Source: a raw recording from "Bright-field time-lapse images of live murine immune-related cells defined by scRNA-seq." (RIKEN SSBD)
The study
The depositors filmed single live mouse cells in bright field, then isolated each with an automated cell picker and profiled it by single-cell RNA sequencing, which gave its type. One set covers three cell lines (T cell, leukemia, hematopoietic progenitor); the other covers primary peripheral blood mononuclear cells (CD4+ T, CD8+ T and B cells).

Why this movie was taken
It is one of many recordings pairing a cell's live appearance with its sequencing-defined type, and was not chosen for any event. It shows one primary CD4+ T cell. No genotype, treatment, stimulus or control is recorded; medium, temperature and substrate are unknown. Nikon Ti2-E inverted microscope, 20x objective, one focal plane, greyscale transmitted light. There is no reporter: brightness is optical contrast and depends on focus. 30 frames, 1 min apart, 0 to 29 min. Single panel, 32 x 32 µm, enlarged 4x from 100 x 100 px (0.08 µm per pixel as shown), so fine detail is interpolated; fixed contrast, no frames dropped or averaged. The crop appears re-centred on the cell in each frame (inferred), so travel cannot be read from position. Any other cell in view is of unknown type.

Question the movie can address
What do the cell's outline, size and internal texture look like over 29 min, and does any of them change?

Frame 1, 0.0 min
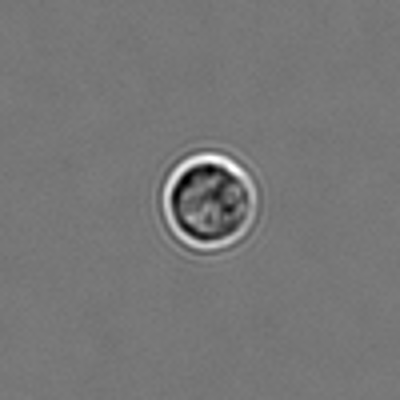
This is a single mouse CD4+ T cell, a helper lymphocyte that circulates in blood until its T-cell receptor meets peptide on MHC class II. In a resting T cell, the nucleus fills most of the volume, with only a thin shell of cytoplasm holding a few mitochondria and other organelles. Beneath the membrane, cortical actin, linked to it by ezrin-family proteins, and a vimentin cage are known to keep circulating lymphocytes round and stiff. Chemokine or receptor signals loosen that cortex, letting the cell polarise, extend a leading edge and trail a uropod within minutes; growth into a blast takes many hours. The recording asks whether this cell, with no recorded stimulus, keeps or changes its shape, size and texture over half an hour.

At the start the cell is rounded and unpolarised, about 6–7 µm across depending on where its edge is taken within the diffraction ring, which fits a small, non-blast lymphocyte. It shows no lamellipodium, uropod or large bleb; one slight flattening of the rim, beside a small rounded body inside, could be a local cortical irregularity. The smooth, sharp edge suggests an intact membrane. The mottled interior probably combines clumped chromatin with overlying organelles, which unlabelled contrast cannot separate.

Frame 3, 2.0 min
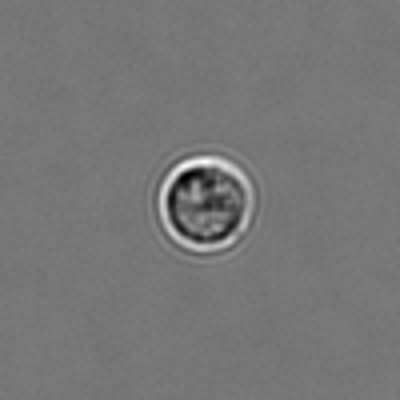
The T cell stays round and unpolarised, but its surface and interior are not static. The flattening beside the small rounded body softens, and by 1 min a second shallow flattening appears about a quarter-turn further round the rim, leaving only a slight nick there at 2 min. Over that first minute the main dark internal patches keep their arrangement but turn together by about 15° in the image plane, so the cell rolls slightly as a unit. So small a turn, in the opposite sense, cannot have carried the first flattening to the new place. Small, local changes in cortical actomyosin tension are a plausible cause, though they are near the resolution limit.

Between 1 and 2 min the interior reorganises more: the patches give way to a central dark band, and the rounded body can no longer be picked out. Mitochondria and vesicles crowded around the nucleus could move this far in a minute by motor transport, but the cell tilting, or a small focus shift, would also bring different structures into view. Diameter is essentially unchanged, which argues against marked swelling or shrinkage, and no leading edge or uropod has formed.

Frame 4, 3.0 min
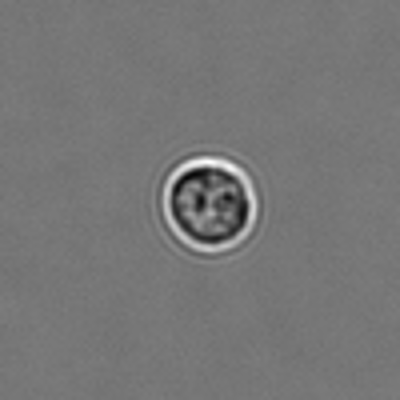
The T cell remains unpolarised but becomes slightly oval while the structures seen inside it change again. Its outline is about 5–7% longer in one direction than across it, having been nearly circular at 2 min; projected area hardly changes, so this is a mild reshaping, or an oval cell turned side-on, rather than swelling. Inside, the central dark band is replaced by two compact dark bodies, one on each side of the middle, and the dark crescent under one side of the rim thins while a dark patch appears along the opposite edge. Such wholesale change within a minute need not mean internal remodelling. A free sphere this size in watery medium would turn by tens of degrees per minute from thermal motion alone, so a loosely attached cell tumbling is probably a major contributor. Organelle movement or a focus shift could add to it, and the two bodies cannot be assigned to chromatin or mitochondria.

The earlier nick in the rim is gone, and a shallow shoulder now sits beside the new dark patch. This may be a fresh cortical irregularity or an existing one turned into profile. The elongation comes with no leading edge or uropod.

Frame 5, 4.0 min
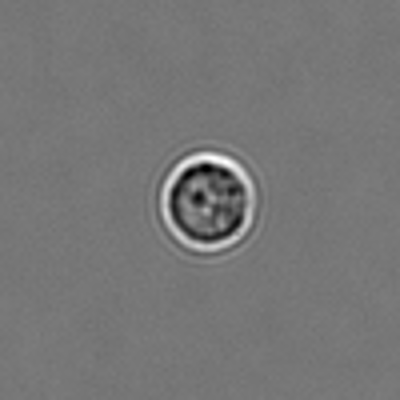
The T cell loses some of the elongation seen at 3 min and stays unpolarised, while its interior looks lopsided. One half has become smooth around a single compact dark body, while the other half is crowded with small patches reaching the rim. A likely reading is an off-centre nucleus beside a pocket of cytoplasm holding mitochondria, Golgi and vesicles, a common lymphocyte layout. The compact body could be a chromocentre or nucleolus, both prominent in mouse nuclei, but an overlying organelle would look similar.

Much of the interior matches that of 3 min once turned by about 30° in the image plane. The compact body lies only about 0.9 µm from the cell's centre, and its position changes little; its partner at 3 min can no longer be identified with confidence. The cell therefore probably turned partly as a unit, with some tilt, focus change or local organelle movement added, which is the size of turn expected of a loosely held sphere.

The rim beside the granular half is slightly flattened, its dark patch gone. The outline is now only about 2–4% longer in one direction, and its long axis has moved round in the same sense as the interior. This is not polarisation: there is no leading edge or uropod.

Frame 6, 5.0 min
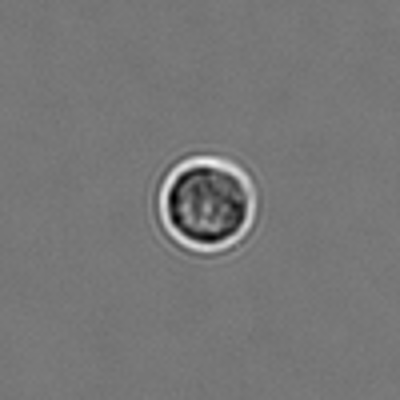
The T cell remains slightly out of round but keeps no settled axis, so the asymmetry seen at 3 and 4 min did not develop into polarity. The outline is still about 3–5% longer in one direction, depending on which edge is used, but its longest direction now lies nearly at right angles to that of 4 min, with projected size nearly the same. Either cortical tension shifted from place to place, or a slightly uneven cell turned; the change is too small to decide. A flattening of the order of 0.2 µm deep lies on the shoulder beside the formerly granular half, but there is still no protrusion.

The interior has lost its lopsided look: the compact dark body is gone, and elongated streaks and small patches spread across the cell. A chromocentre or nucleolus would not normally dissolve in a minute, so it has more likely left the focal plane or been overlain. No turn in the image plane brings the two patterns into register. A tilt that brought the organelle-rich cytoplasm over or under the nucleus would explain this, though a focus shift, which the wider bright halo allows, or organelle movement could contribute.

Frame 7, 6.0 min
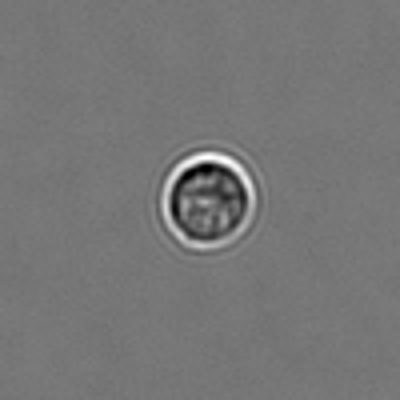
The T cell gains a new, sharper irregularity in its surface while staying round overall. A short stretch of the rim flattens and ends in a small corner, roughly opposite the faint shoulder of 5 min, which has rounded out. A local change in cortical tension, or a shallow fold in the membrane, could produce this within a minute; the cell could also have turned an existing fold into profile. The corner does not extend as a bleb or leading edge, and diameter changes by only about 2%, so there is no sign of swelling or sustained polarity.

The interior is rearranged again: the streaks give way to a dark band across the middle with smaller patches on one side, and the heaviest dark rim shifts to nearly the opposite edge. A simple half-turn in the image plane would carry the interior pattern round with it, and it does not. Out-of-plane tumbling remains the likelier main cause, with organelle movement or focus contributing. The band recalls the one at 2 min, but cannot be identified as the same structure.

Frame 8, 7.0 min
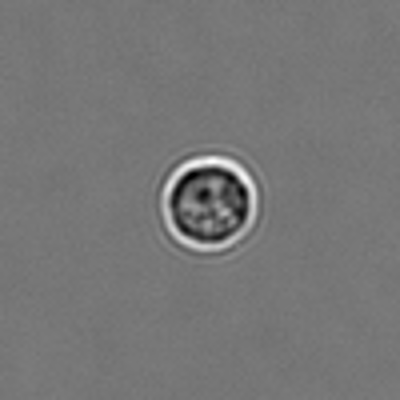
The T cell smooths out the corner seen at 6 min and turns the lopsided side of its interior back into view. A single compact dark body, roughly 1 µm across, sits in a smooth region on one side, while small patches crowd the opposite side. The whole pattern, granular patches included, matches that of 4 min after a turn of about 40° in the image plane. The nucleus and organelle-rich cytoplasm therefore probably kept their arrangement while the cell tilted, or focus shifted, so that they left view and came back. That favours reorientation over repeated internal remodelling, and fits a chromocentre or nucleolus that left focus rather than dissolved. With the surroundings matching too, the body is probably the same one, although its identity remains unknown.

The surface remains slightly uneven: shallow flattenings now lie on the side away from the former corner, one beside a new dark patch under the rim. The corner was therefore either a brief cortical irregularity or a fold turned out of profile. Diameter is unchanged within a few percent, with no protrusion or lasting polarity.

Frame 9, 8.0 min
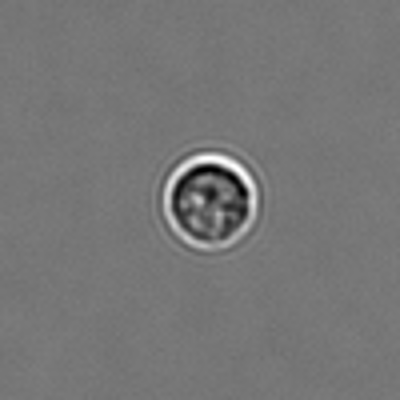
The T cell keeps its internal arrangement over this minute but turns by about 35° in the image plane. The compact dark body moves about 0.5 µm, mostly around the cell's centre and slightly toward it, and the granular side swings round in the same sense. Seen from one moment to the next this looks like broader streaks replacing small patches, but much of the pattern is recovered once the turn is undone. A turn of this size within a minute fits thermal rotation of a loosely held cell; fluid drift could also push it. The remaining differences leave room for slight tilt, organelle movement or a focus shift, which would also blur the dark body and thicken the dark crescent along the far rim.

The rim does not follow the interior: the dark patch beneath it keeps its position, and the flattening on the granular side stays near its former place and becomes straighter. Either the surface contour re-formed as the cell turned, or the nucleus and organelles turned within the cortex; one focal plane cannot separate these. The outline is only about 2% longer in one direction, without a leading edge, uropod or bleb.

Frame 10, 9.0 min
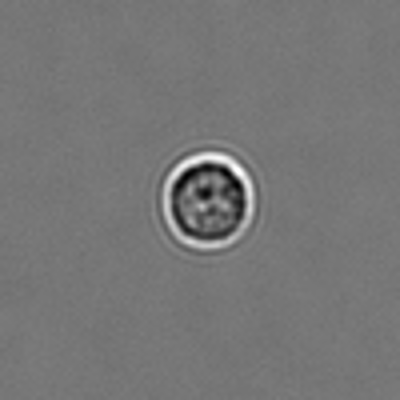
The T cell swings back by about 40° in the image plane, undoing the turn of the previous minute. The compact dark body lies only about 0.7 µm from the cell's centre, so even this turn moves it just 0.3 µm; the surrounding patches show the turn more clearly, and the interior again lies almost as it did at 7 min. The body becomes darker and sharper, so it has probably come closer to best focus. Three consecutive frames with such a body, keeping its place among the other structures, strengthen the case for one durable structure, such as a chromocentre or nucleolus. Opposite turns in successive minutes fit random thermal rotation, or a cell rocking about a weak contact.

The flattening on the granular side has rounded out, and a new shallow dent now lies about a quarter-turn away along the rim, further than the turn alone would carry it. Local relaxation and tension in the cortex, or a slight tilt bringing another facet into profile, could explain the difference. The outline is about 5–6% longer in one direction at nearly the same projected size, and no bleb, leading edge or uropod forms.

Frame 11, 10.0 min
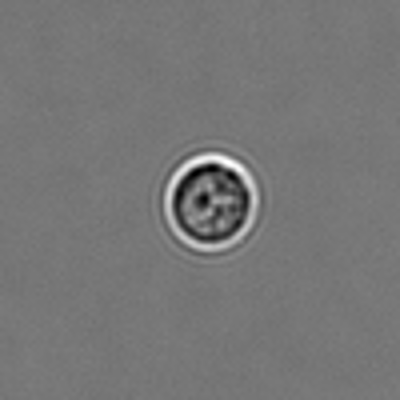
The T cell turns largely as a unit over this minute, rotating about 30° in the image plane. The compact dark body shifts about 0.5 µm around the cell's centre while keeping a similar distance from it, and several granular patches shift in the same rotational sense, so nucleus and organelles probably moved together. The interior now lies almost exactly as it did at 4 min, with the dark body in a smooth half, a small bright spot beside it and granular cytoplasm opposite. That return to the same layout after six minutes points to a durable internal arrangement seen from changing directions. Some patches alter in shape, leaving room for slight tilt, focus change or local organelle movement.

A turn of this size fits thermal rotation of a loosely held cell, though fluid drift could also push it. A shallow dent remains in the same general part of the rim, but the contour as a whole does not turn with the interior, so it need not be one fold carried round with the cell.

The outline appears less than 2% larger in area, within edge and focus uncertainty. The cell makes no bleb, leading edge or uropod.

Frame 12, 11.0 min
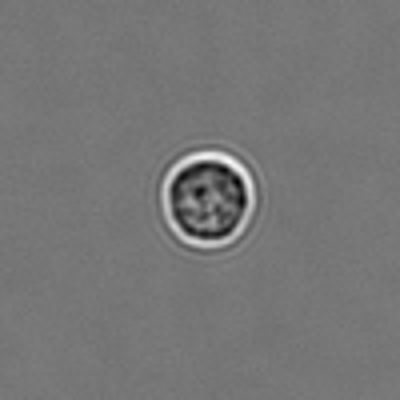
The T cell's surface becomes more faceted while its internal layout stays recognisable and turns part of the way back. Several shallow flattenings now meet at blunt corners around the half of the rim away from the earlier dent, where the outline was smoothly curved at 10 min. Uneven actomyosin tension or slight membrane slack could produce several facets within a minute, though tilt may also bring existing ones into profile. The cell is no larger, at most 2% shorter along one axis, and extends no bleb, leading edge or uropod.

The compact dark body moves about 0.3 µm, mostly away from the cell's centre, and looks smaller and less dark. The interior matches that of 10 min only moderately, after a turn of about 25° in the sense opposite to the two previous turns, but it matches 7 min well at a net turn of only about 12°. The cell therefore seems to be rocking back and forth about much the same orientation. New patches also break up the smooth region around the body, so a modest out-of-plane tilt, organelle movement or focus change probably contributes.

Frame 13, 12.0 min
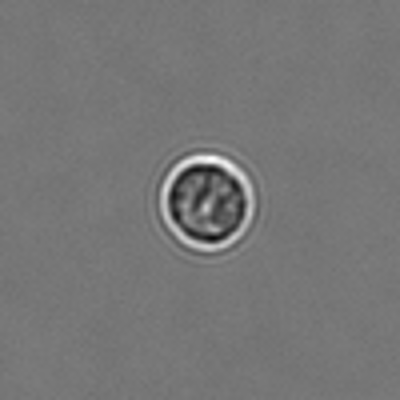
The T cell loses its main internal landmark and becomes slightly oval while keeping its projected size. The compact dark body, followable since 7 min, gives way to an oblique dark streak about 3 µm long through nearly the same place, with a broader dark area beside it and a bright spot between them. A chromocentre or nucleolus is unlikely to stretch this far in a minute. More likely, a tilt or focus shift hid the body and brought another structure into view, such as a nuclear fold or aligned mitochondria. No turn in the image plane alone reproduces the new pattern. The streaked look recalls 5 min, but need not be the same view.

The outline is now about 4–6% longer in one direction, roughly along the streak, because two shallow flattenings on nearly opposite sides narrow the cell across it; elsewhere some blunt corners from 11 min soften. A tilt that puts an oval cell or nucleus into profile would change outline and interior together; alternatively, the cortex tightened slightly on both sides. The cell shows no growth, bleb, leading edge or uropod.

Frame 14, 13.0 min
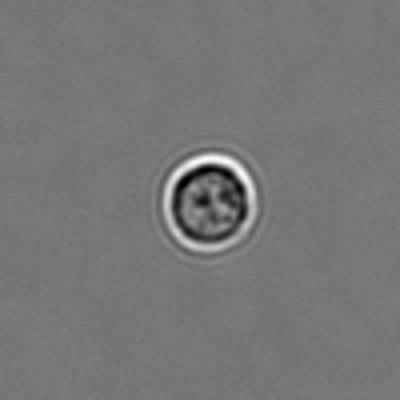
The T cell turns its lopsided layout back into view. A compact dark body, about 1 µm across and 0.5 µm from the cell's centre, lies where the lower half of the 12 min streak was, and an irregular dark cluster lies toward the rim beyond a clear gap. Body, gap and granular side together match the view at 10 min after a turn of about 30° in the image plane. The landmark therefore probably left focus or was overlain at 12 min rather than dissolving, and the arrangement of nucleus and organelles outlasted the change. A nuclear fold or row of organelles tilted end-on remains possible for the body itself. The layout also recalls the pair at 3 min.

The cortex keeps a shallow flattening near one of those seen at 12 min, while its opposite partner rounds out and new flattenings form elsewhere. The outline stays about 5% longer in one direction at nearly unchanged projected area, but that direction has swung by nearly 50° since 12 min. A mildly uneven cell tilting, or small shifts in cortical tension, could explain this; the cell is not swelling and has no bleb, leading edge or uropod.

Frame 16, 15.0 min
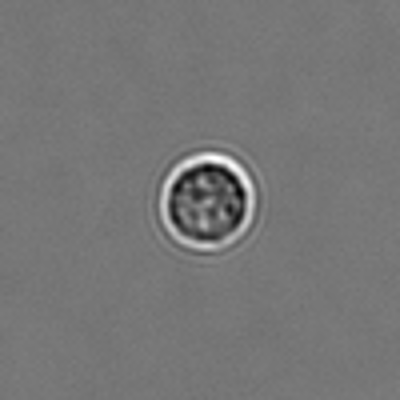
The T cell loses the slight elongation of 13 min, becoming nearly circular by 14 min and staying within about 3% of round at 15 min, with projected size unchanged within a few percent. It was therefore a passing reshaping or tilt, not the start of polarisation. The cortex stays uneven: a flattening with a blunt corner at 14 min gives way to several shallow facets around the rim, with no bleb, leading edge or uropod.

The interior becomes granular almost throughout. A compact dark body is still present at 14 min but about 0.6 µm from its former place and further out, among patches that no in-plane turn matches to 13 min, so it may be the same body after a tilt or a different one. Between 14 and 15 min most of the granular pattern turns together by about 30° in the image plane, and the body fades into a broader smudge as it goes. Nucleus and organelles therefore again moved largely as a unit. The thinner dark rim at 14 min leaves room for a focus shift, so the added granularity alone does not show that chromatin or organelles reorganised.

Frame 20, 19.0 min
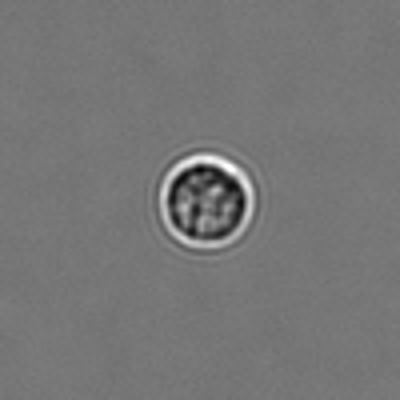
The T cell keeps its small, round, unpolarised form while its cortex is dented and smoothed locally. A shallow notch at 16 min, about 0.2 µm deep and with facets elsewhere on the rim, rounds out by 17 min. A flattening then appears in a neighbouring sector at 18 min, and a sharper one lies close to the site of the notch by 19 min. A weak spot in cortical tension, or a membrane fold turning in and out of profile, could explain this; it never becomes a bleb or leading edge.

The interior is rearranged at 16 min, then a compact dark body appears about 0.9 µm from the cell's centre at 17 min. It breaks into smaller patches at 18 min, and a streak running toward the rim occupies nearly the same place at 19 min. No turn in the image plane clearly links the views from 15 to 18 min; between 18 and 19 min a turn of about 25° is possible but only weakly supported. Tilt, focus and organelle movement therefore cannot be ranked here. The outline is about 4–6% longer in one direction at 17 min but only about 3% at 19 min, without swelling.

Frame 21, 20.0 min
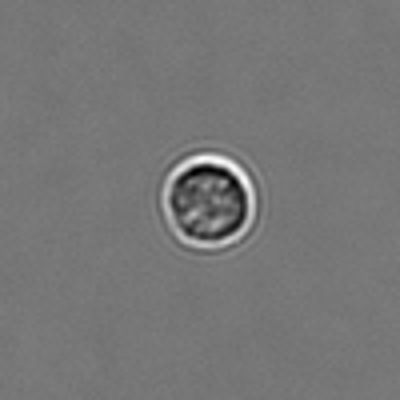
The T cell smooths the flattening that had sharpened by 19 min, and its cortex becomes straighter along a different stretch, roughly opposite, which ends in a blunt corner. Relaxation at one site and new tension at another could do this within a minute. However, the interior changes too, so the cell may simply have turned one facet out of profile and another in. The straight stretch leaves the outline about 4–6% longer in one direction when measured between its extremes, at nearly the same projected size, with no bleb, leading edge or uropod.

The dark streak that reached the rim is gone. Oblique bright streaks with a small dark patch between them now occupy that half, and the dark patch under the former flattening merges into a broad crescent. No turn in the image plane brings this pattern into register with that of 19 min, so tilt is probably the main cause. The softer internal contrast also allows a focus shift, so it does not show chromatin or organelles dispersing.

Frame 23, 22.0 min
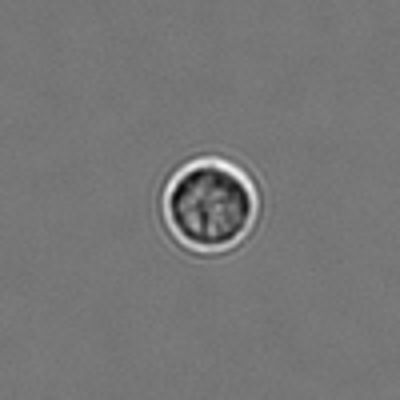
The T cell stays small, round and unpolarised while both its surface irregularities and its visible interior change in each minute. The straight stretch of cortex and blunt corner seen at 20 min soften by 21 min, leaving a slight nick nearby. By 22 min that side is smooth, and a new small notch with a shallow flattening beside it lies roughly a quarter-turn away.

Inside, an irregular dark patch about 1 µm from the cell's centre stands out at 21 min, then a dark streak nearly 3 µm long runs from near the centre toward the rim at 22 min. If the patch became the streak and the nick became the notch, they would have moved in opposite rotational senses, so a simple in-plane turn does not explain both. Tumbling out of plane, plus brief local changes in cortical tension, is more likely. The streak resembles those at 12 and 19 min and may be a recurring view of a nuclear fold or aligned organelles, but the dark rim also thins, so focus may contribute. Projected size is unchanged within a few percent, with no bleb, leading edge or uropod.

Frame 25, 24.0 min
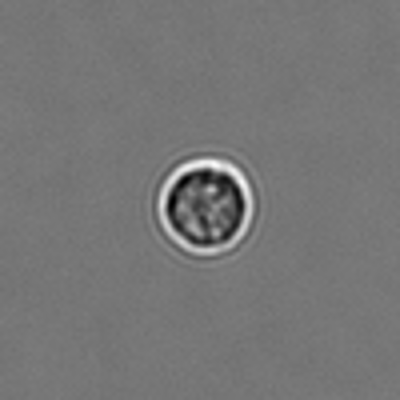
The T cell passes through a somewhat different view at 23 min, then at 24 min returns to much of the layout seen at 22 min, with a net turn of only about 15–20° in the image plane over the two minutes. The dark streak shortens to a compact body at 23 min, then a streak about 2 µm long reappears about 0.4 µm from its earlier place, a shift that the net turn explains. The steps suggest a swing of roughly 30° one way, which is weakly supported, and about 15° back, which is clearer. This fits one structure, such as a nuclear fold or aligned organelles, rocking toward end-on and back, though a focus shift could do the same. It weakens the persistent tumbling I favoured at 22 min, and means some earlier compact bodies may not have been chromocentres or nucleoli.

The cortex flattens between two blunt corners around the notch at 23 min. A notch again about 0.2 µm deep lies at 24 min about 13° further round, in step with the interior, so a dent or membrane fold probably persists there and is carried with the cell. A bright spot nearly 1 µm across now lies beneath it, perhaps a vesicle or a focusing effect of the dent. New shallow facets form on the opposite side, without growth, bleb or leading edge.

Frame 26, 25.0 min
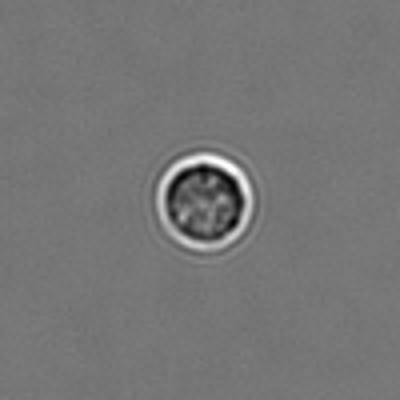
The T cell keeps its round, unpolarised form, but its cortex loses the notch of 24 min. A small blunt corner replaces it in nearly the same sector, with a flattened stretch leading away to a second corner. A membrane fold seen from a slightly different angle, or a local shift in cortical tension, could turn a dent into a corner. The sector therefore remains uneven, but a fixed dent is less certain than I suggested. The facets on the opposite side soften, and no bleb or leading edge forms.

Inside, the dark streak fades to a faint smudge near its former place, while the bright spot beneath the notch dims with little displacement. The bright halo around the cell widens by a few percent, but the dark body it encloses is unchanged in size, which suggests a change in focus or cell height rather than swelling. Focus may thus explain much of the lost streak, although a new dark patch under the rim and rearranged smaller patches leave room for tilt or organelle movement.

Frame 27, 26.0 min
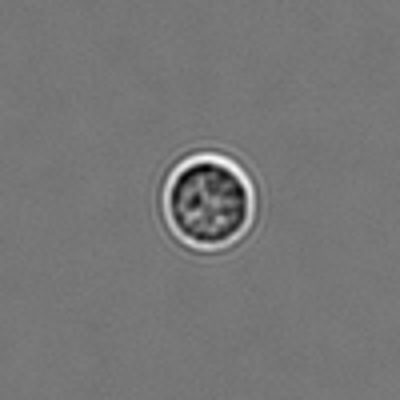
The T cell becomes slightly longer in one direction, by about 4–7% depending on which edge is used, mainly because it narrows across the other axis. Projected area therefore does not grow, and a mild change in cortical tension or a tilt would suffice. The blunt corner of 25 min rounds off, while the cortex straightens along about a quarter-turn away, between two soft corners. No bleb, leading edge or uropod forms, so this is not polarisation.

Inside, a compact dark body about 1 µm across now stands out roughly 1 µm from the cell's centre, near a faint patch at 25 min. A bright patch beside it stays in nearly the same place, so a complete turn is unlikely. The patches generally sharpen and the halo narrows, which supports focus as part of the 25 min fading. The body could be a chromocentre, nucleolus, nuclear fold or aligned organelles seen end-on, and slight tilt probably contributes too.

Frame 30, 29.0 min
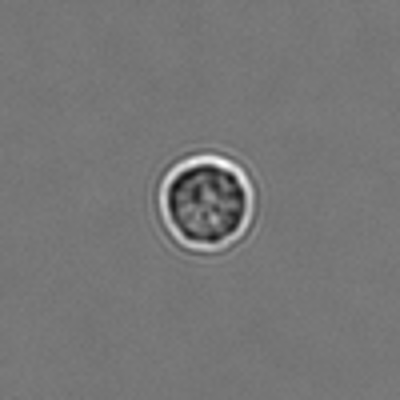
The T cell ends the half hour small, round and unpolarised, rocking back to a layout it showed earlier while its cortex still dimples. The interior turns about 25° by 27 min and about 20° back by 28 min, and the compact dark body moves about 0.5 µm in all. At 28 min the body, the bright spot beside it, the smooth half and the granular half match the view at 10 min with a turn of less than 10°. The arrangement of nucleus and organelles has therefore probably lasted through the different views between. By 29 min a paler, elongated patch lies near the body's former place; the paler rim suggests focus contributes, alongside tilt.

The straight stretch of 26 min softens at 27 min, then a notch about 0.2 µm deep cuts into that sector at 28 min and opens into a shallower dent by 29 min. A fainter kink lay in the corresponding sector at 10 min, so this may be an old fold coming back into profile as well as new cortical tension. A second small irregularity, about a quarter-turn away, persists from 27 to 29 min.

The slight elongation lessens by 29 min without growth. Across the recording, the cell shows no sustained polarity, swelling, blebbing or blast growth, consistent with a quiescent lymphocyte with an intact membrane. Reorientation explains some of its texture changes, but tilt, focus and organelle movement cannot be fully separated.

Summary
A resting T cell is known from other work to stay round because membrane-associated, phosphorylated ezrin and moesin stabilise its actin cortex and suppress protrusions, until chemokine signals release them and the cell polarises [PMC3619129]; vimentin adds stiffness. This cell, about 6–7 µm across, kept that form for 29 min. That size matches the roughly 156 fL measured for non-activated mouse blood CD4+ T cells [PMC5532204]. Its outline was mildly oval at times, most at 3 and 12 min (about 4–7%), but with a shifting axis that never became polarity. Shallow dents and facets, mostly 0.1–0.25 µm deep, came and went, with notches at 16, 23–24 and 28 min.

The interior often looked different from minute to minute, yet one lopsided layout kept returning: a compact dark body in a smooth half, with granular cytoplasm opposite. It was seen at 3–4, 7–11 and 13 min, and again at 28 min almost exactly as at 10 min. Between 7 and 11 min the interior swung about 35°, back 40°, a further 30°, then forward about 25°. The nucleus and organelles therefore probably kept their arrangement while the cell rocked and tilted, with focus and organelle movement contributing. No bleb, leading edge, uropod or swelling appeared, which fits a resting cell with an intact membrane but does not prove quiescence.

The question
The movie answers much of it. Outline and size are clear: the T cell stays nearly circular and its projected area holds within about 2% of its mean with no trend. Two other CD4+ cells in the same dataset show that larger events would have been visible: one begins with a tail and rounds up within minutes, another grows a large pale bulge late in its recording. Local contour does change, from one slight flattening at 0 min to facets at 11 min and a dent at 29 min, but by less than one camera pixel, with no steady trend. Texture also changes visibly, from a dark band at 6 min to a compact body at 11 min and softer streaks at 20 min. In-plane turning explains part of this, as at 0–1, 7–10, 14–15 and 26–28 min; for most other steps tilt, focus and organelle movement cannot be separated with one focal plane and 1 min sampling. Volume cannot be measured directly, and nothing here tests whether these features distinguish CD4+ T cells.

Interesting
First, the internal layout returned after 18 min in nearly the same in-plane orientation (10 and 28 min), although a free sphere of this size should drift through far more than a quarter-turn in that time by thermal rotation alone. Weak adhesion, or an off-centre, dense nucleus settling downward, may restrain the cell. Confidence is high that the layout recurred and low to moderate for restraint, since chance or focus shifts could contribute. Tracking 3D rotation on adhesive and non-adhesive surfaces, without flow, would distinguish them.

Second, the contour did not usually turn with the interior, as between 7 and 9 min, although the notch moved with it between 23 and 24 min. Facets may re-form through local actomyosin tension, or be folds tilting in and out of profile; confidence is low because the dents are so shallow. Fast imaging of F-actin and membrane, with and without myosin II or actin inhibitors, would test this.

Third, a dark streak shortened to a compact body and lengthened again between 22 and 24 min, with a net turn of only 15–20°. It could be one nuclear fold or row of organelles rocking in and out of view; confidence is low to moderate, since focus could mimic it. Rapid z-stacks with DNA and mitochondrial dyes would identify it.

